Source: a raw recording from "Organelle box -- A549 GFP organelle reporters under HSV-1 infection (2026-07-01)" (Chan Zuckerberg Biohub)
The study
Live A549 human lung adenocarcinoma cells, each well carrying one GFP-tagged organelle marker, are left uninfected or infected with mCherry-tagged herpes simplex virus 1 at MOI 3 and imaged every 3 h on a spinning-disk confocal.

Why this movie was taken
It is one uninfected control field (well A5) of the G3BP1 set, which has 9 control fields and 16 infected fields (well B5), collected for comparison. Top left: GFP-tagged G3BP1, a marker for stress granules, as the archive's maximum projection, which may not span the cells' whole depth. Top right: label-free phase, reconstructed from brightfield, one plane. Bottom left: the virus's mCherry channel, one plane; no virus was added here. Bottom right: Hoechst (DNA), one plane. Seven frames, at 0, 3, 6, 9, 12, 15 and 18 h after virus was added to the infected wells; 0.351 µm per pixel. Cells can move, divide or detach unseen between frames. Fluorescence is shown with gamma 0.7 and fixed contrast, and the brightest parts can saturate. Bleaching, drift and focus are not corrected. Fields of one well may overlap and are not independent replicates. The field was not chosen for what it shows and may be uneventful.

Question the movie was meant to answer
Without virus, what do the G3BP1 signal, cell shape, cell number and nuclei look like over 18 h, as a baseline for the infected wells?

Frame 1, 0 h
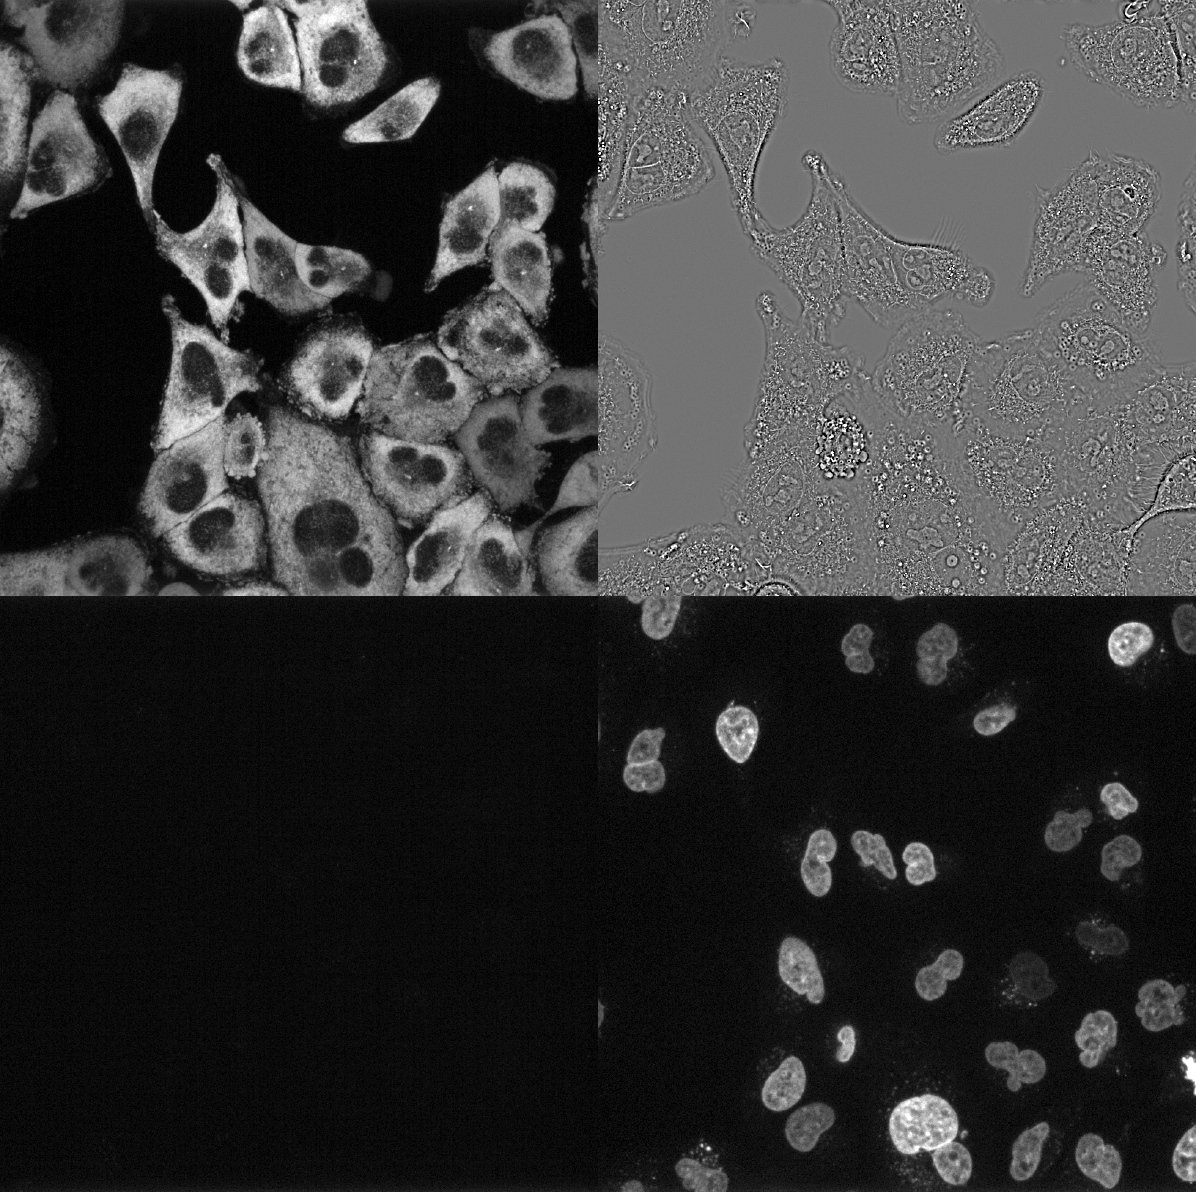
These A549 lung carcinoma cells are holding G3BP1 in its dispersed, unstressed state. G3BP1 is a cytoplasmic RNA-binding protein. In other work, when stress kinases such as PKR phosphorylate eIF2α, initiation stalls, ribosomes run off, and the exposed mRNA drives G3BP1 to condense into stress granules. HSV-1 is known to counter this pathway, with ICP34.5, Us11 and vhs among its tools (PMC6821131), so the infected wells ask whether granules form or are suppressed. This field shows what the cells do without virus.

G3BP1 fills the cytoplasm and is largely excluded from the nuclei, varying in level from cell to cell. About a dozen cells carry one or two small bright foci, usually near the nucleus; these could be tiny condensates or something else, but no cell shows the many granules of an acute stress response. The mCherry channel is empty, as expected.

The cells are spread in islands covering a little over half the field, some pulled into tapered processes. Many nuclei are lobed or paired, and one giant cell has a huge nucleus beside a smaller one, suggesting earlier failed divisions. At the right edge, a cell with ragged, intensely Hoechst-bright DNA, G3BP1 throughout and retraction fibres is probably in mitosis. One small, blebbed, strongly granular cell has compact DNA; it may be dying, or it may be only loosely attached or freshly divided, which one frame cannot separate.

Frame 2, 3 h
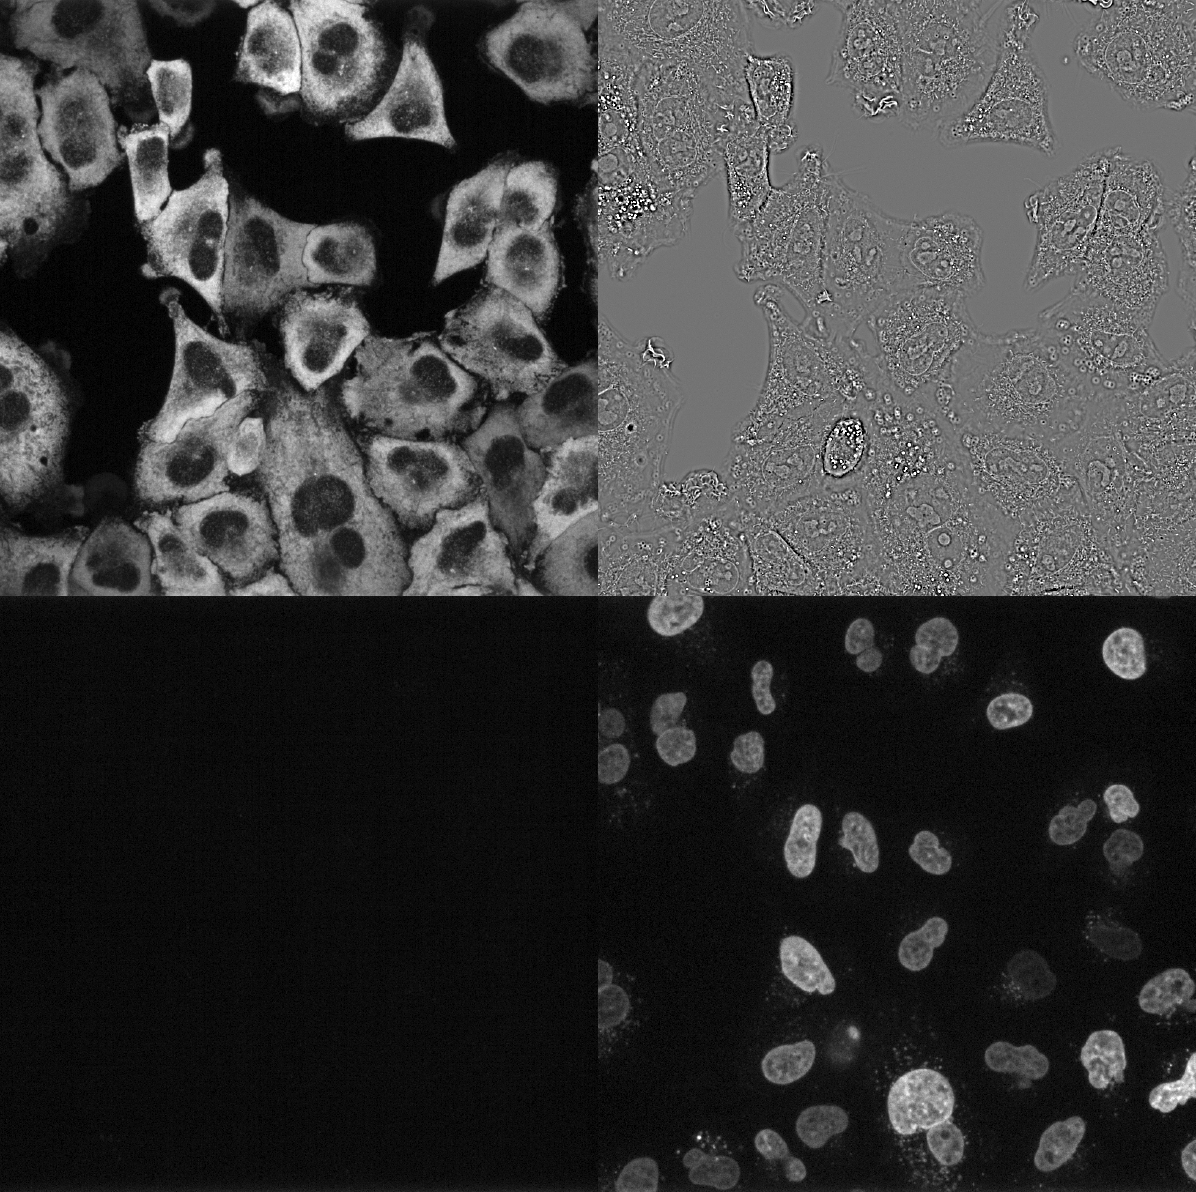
Without virus, the cells are cycling and migrating, and G3BP1 stays dispersed. The long, tapered cell near the upper left has probably divided: where it stretched at 0 h with one large nucleus, two small, narrow cells now sit end to end, each with a smaller, dimmer nucleus. Mitosis fell between frames, so migration cannot be fully excluded. The spindle-shaped cell near the top has spread into a triangle with a long process, while cells at the left and lower edges have moved or spread into view. G3BP1 still forms only sparse small foci, and the brightest of those at 0 h have faded or gone, so neither division nor movement has brought widespread stress granules. If the early foci were condensates, some may have dissolved as the cells settled.

The ragged, intense DNA at the right edge has given way to a textured, elongated nucleus in a cell that has spread, as expected on leaving mitosis. The small blebbed cell has smoothed into an oval and lost its blebs. Its DNA is faint apart from one compact bright patch, which may mean damage or a nucleus lying partly out of plane on top of its neighbours.

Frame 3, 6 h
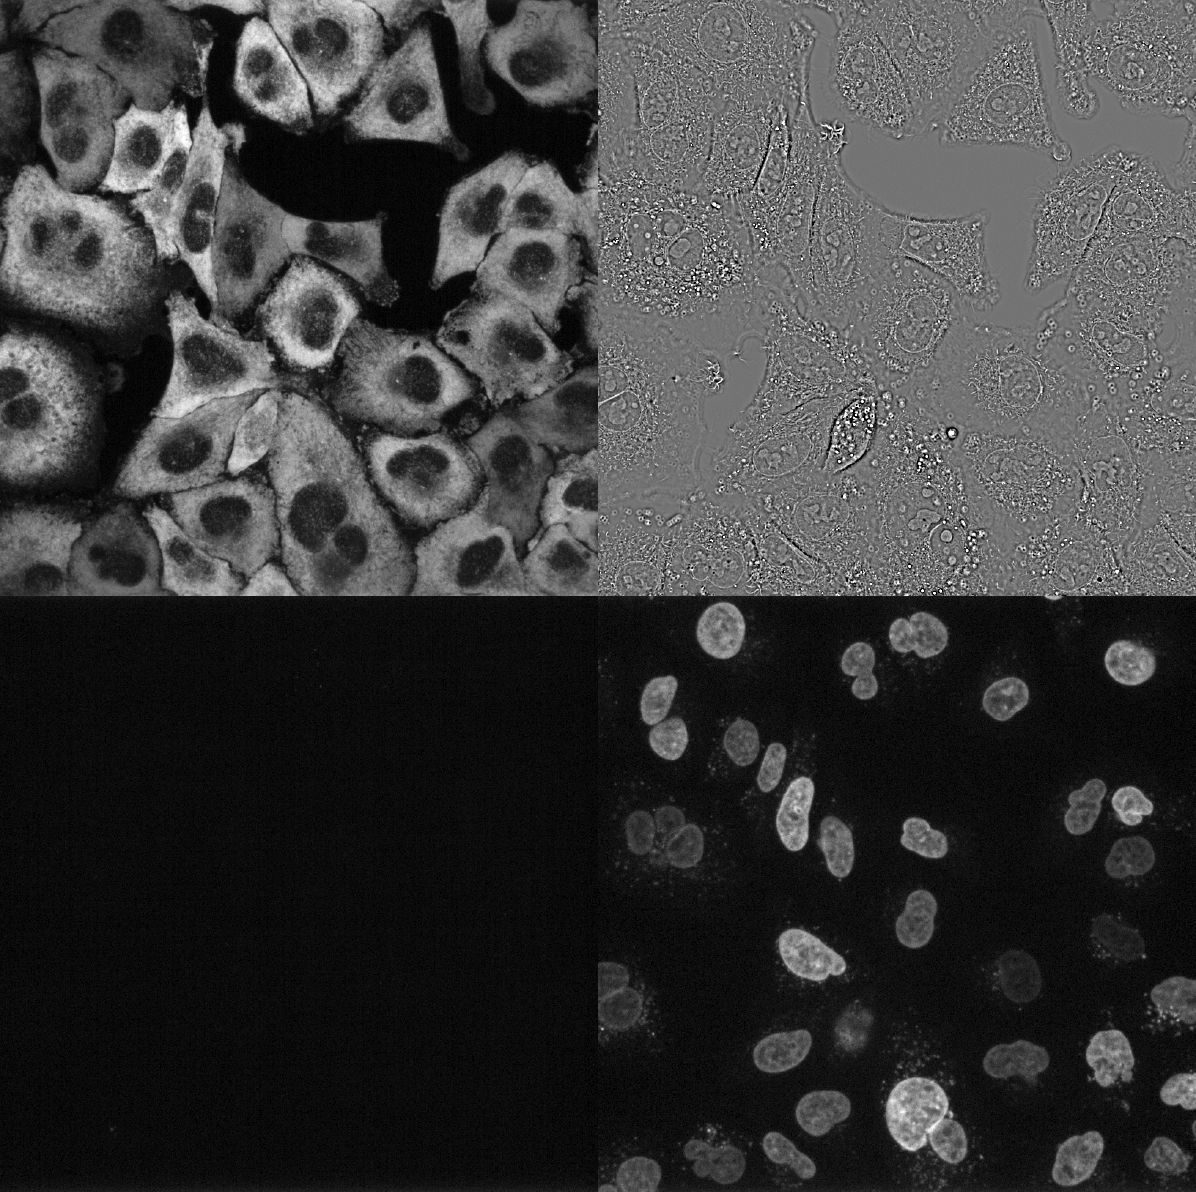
The cells are spreading into the remaining open space and closing gaps between islands. A large cell at the left edge has moved fully into view and shows three nuclei, fitting the failed divisions suspected earlier. Its thin, G3BP1-poor margin is probably a lamella pushed forward by actin. The short, blunt cell beside the central gap has likewise stretched out, ending in a ruffled corner.

The two small, narrow cells now lie side by side; one has broadened and its nucleus has rounded, as expected if daughters re-spread in G1. No mitotic figure is visible, so any further division fell between frames.

The small oval cell has drawn out into a spindle and lost its compact bright DNA patch. Shape change of this kind fits a living cell perched on its neighbours, with its nucleus out of plane.

G3BP1 remains dispersed with only sparse foci, so crowding and movement have not triggered visible stress granules.

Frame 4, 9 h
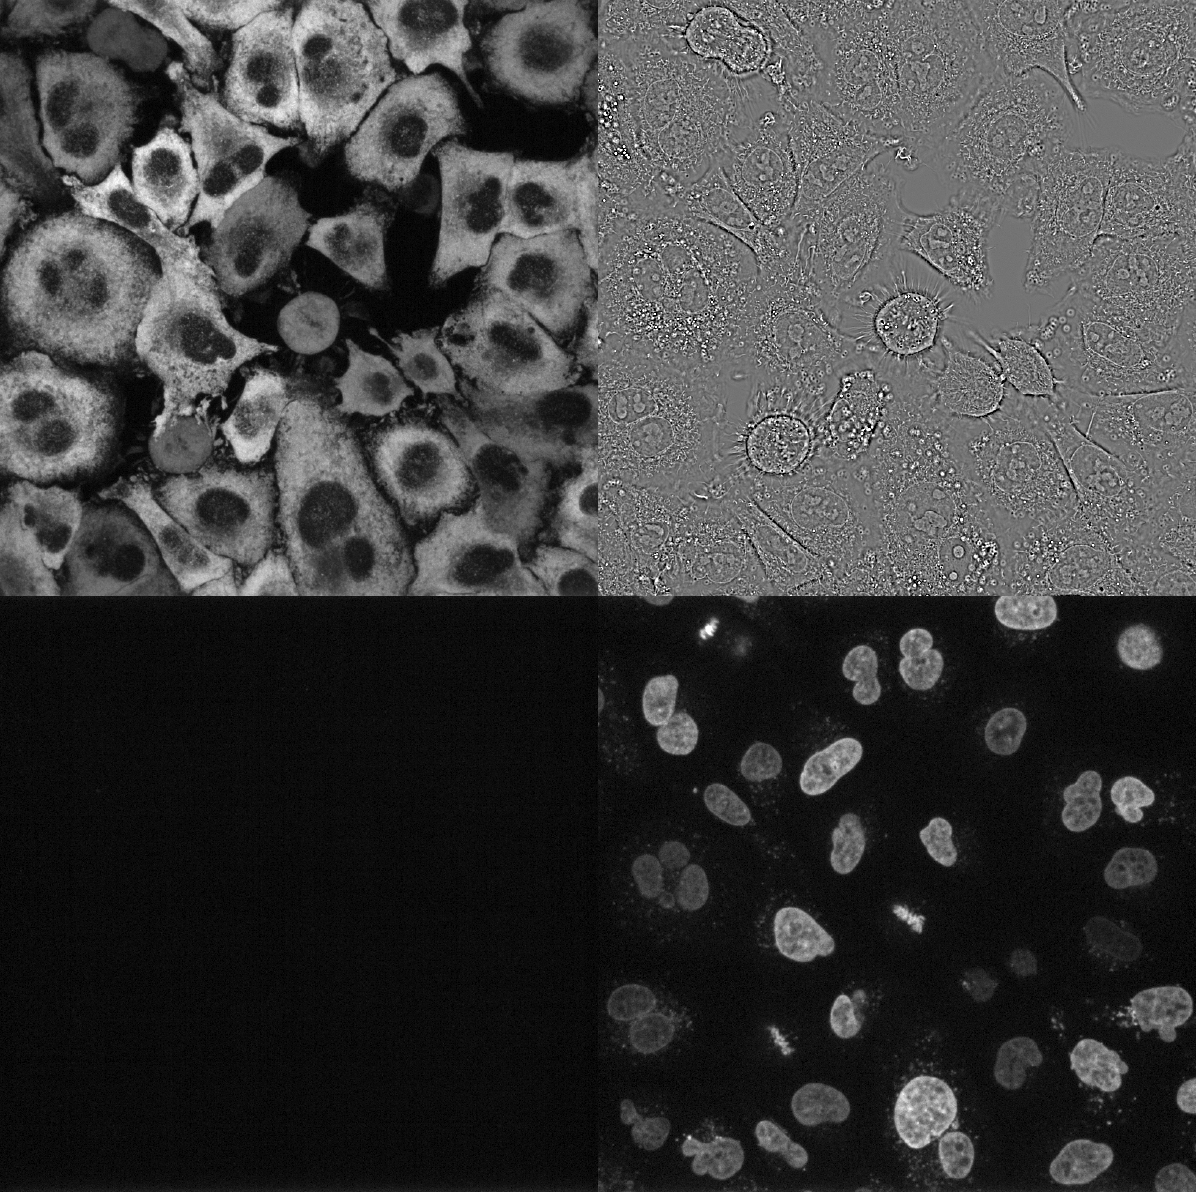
Without virus, several cells are dividing, and this time mitosis is caught directly. The central bright cell and the one below and to its left have rounded up, each with its chromosomes packed into a narrow metaphase plate. Retraction fibres still tether them to where they had spread. The upper-left cell is further along: its peanut-shaped outline and two DNA patches, one faint and probably out of plane, fit anaphase or early cytokinesis. Right of centre, two small cells with small, dim nuclei replace one spread cell whose nucleus was already weakly Hoechst-stained, so they are probably its new daughters.

G3BP1 now pervades the rounded cells, as expected once the nuclear envelope breaks down; a faint darker bar marks the metaphase chromosomes. Their weaker signal could reflect mixing into the former nuclear space or limited projection depth, not necessarily protein loss. No stress granules are evident.

The small oval cell has broadened and shows a distinct nucleus, as a living cell would.

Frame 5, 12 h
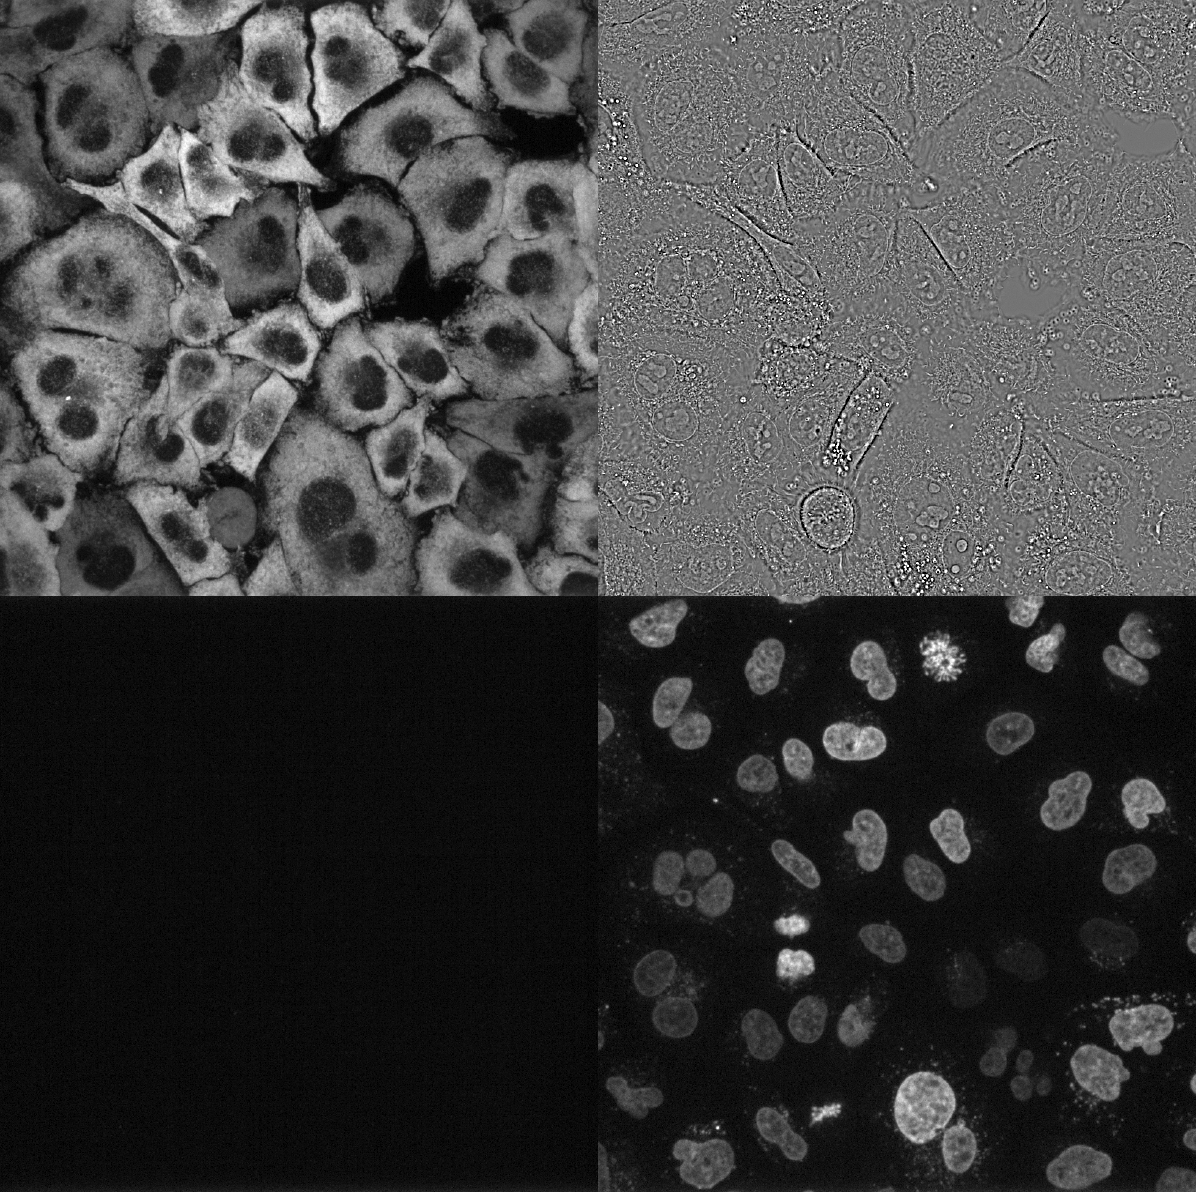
The uninfected cells are proliferating briskly and closing the remaining gaps. The two metaphase cells of 9 h have given way to pairs of spread cells, each with an interphase nucleus, and two dim-G3BP1 cells now lie where the upper-left anaphase was, so all three probably completed division. At the upper right, two cells that each had one large, bright nucleus have been replaced by two pairs with smaller nuclei, so they probably divided wholly between frames. Beside the large multinucleate cell, the broad cell has become two small ones with compact, bright DNA, fitting telophase or very early G1. At lower centre, another new pair has several small nuclear bodies per cell. These may be micronuclei from missegregation, or lobes cut by the single plane.

Others are entering mitosis. One lower cell has rounded into metaphase. Near the top, a cell has condensed its chromosomes but stays spread and still excludes G3BP1 from its nucleus, suggesting late prophase, before full envelope breakdown. The re-spread daughters exclude G3BP1 again, so its loss of exclusion at mitosis is reversible.

Apart from isolated foci, including one bright spot in a binucleate cell, G3BP1 stays dispersed. The small oval cell persists with a broad attachment.

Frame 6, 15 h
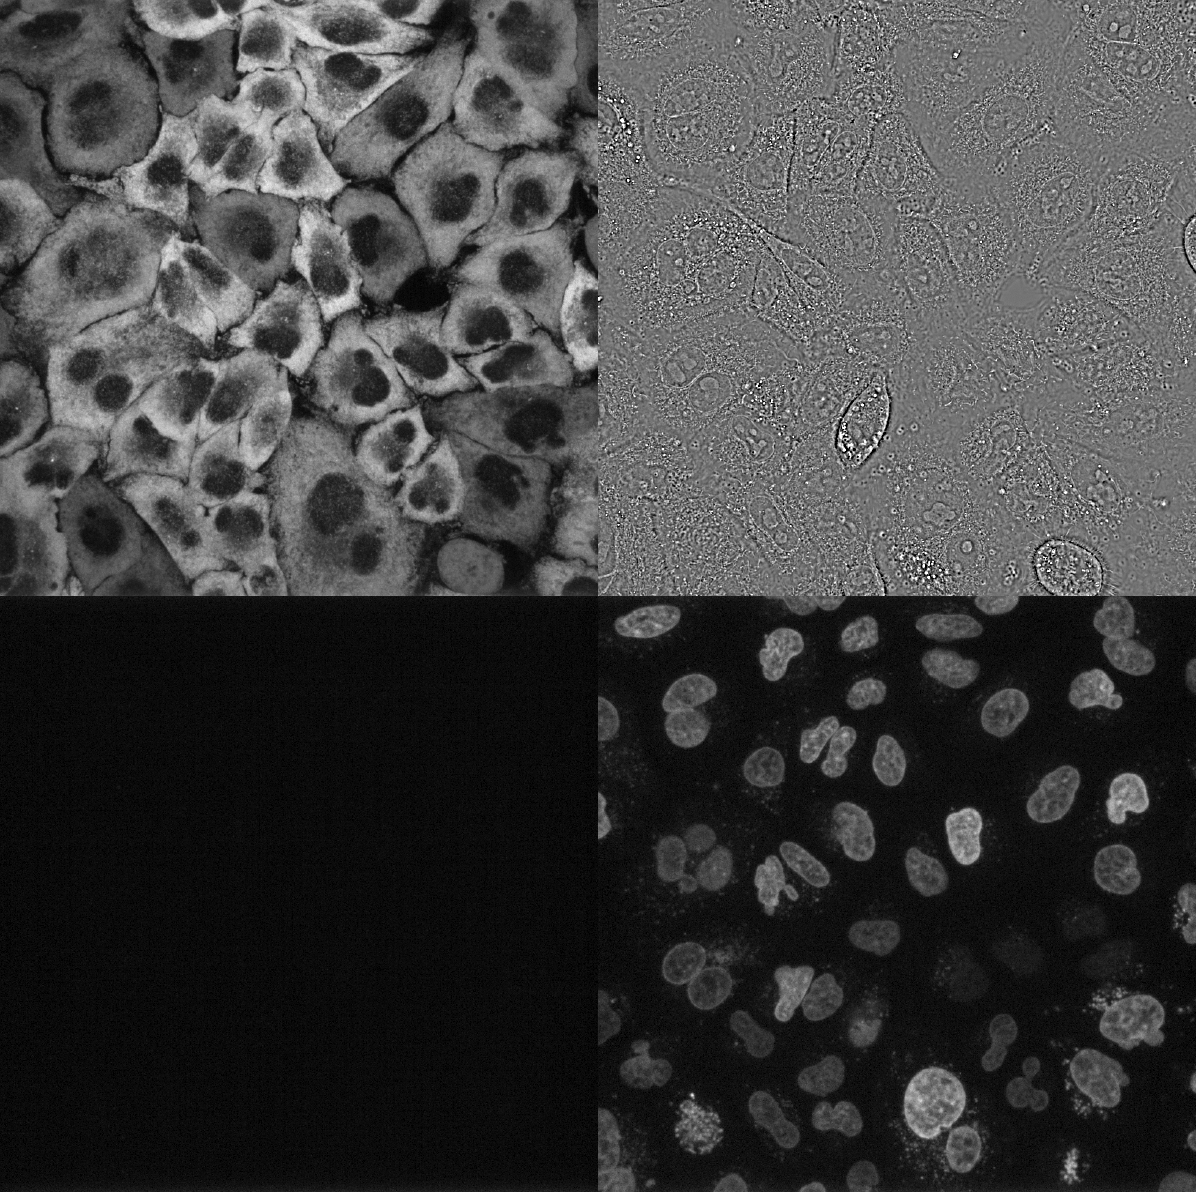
The uninfected cells are still completing divisions and have nearly sealed the layer: the upper-right gap is closed and the central one has shrunk to a small opening. The lower metaphase cell has given way to two spread cells with interphase nuclei. The late-prophase cell near the top has probably divided too, as two neighbours there now have smaller nuclei. Just beside them, four nuclei of 12 h, two of them large and bilobed, have become six smaller ones, so two more cells probably divided unseen. The telophase pair has re-formed irregular nuclei and spread. To the right of centre, a weakly Hoechst-stained cell is now two, both dim, with a clear gap between them.

More cells have entered mitosis. One at lower left has condensed chromosomes but still excludes G3BP1, so its nuclear envelope is probably largely intact; one at lower right has rounded into metaphase, with G3BP1 throughout. A third, cut by the right edge, has rounded and may be mitotic as well.

The suspected micronuclei in the lower-centre daughters now mostly look joined by narrow necks, favouring lobed nuclei cut by the single plane.

G3BP1 stays dispersed with only sparse foci, so neither repeated division nor near-confluence has triggered a visible stress-granule response.

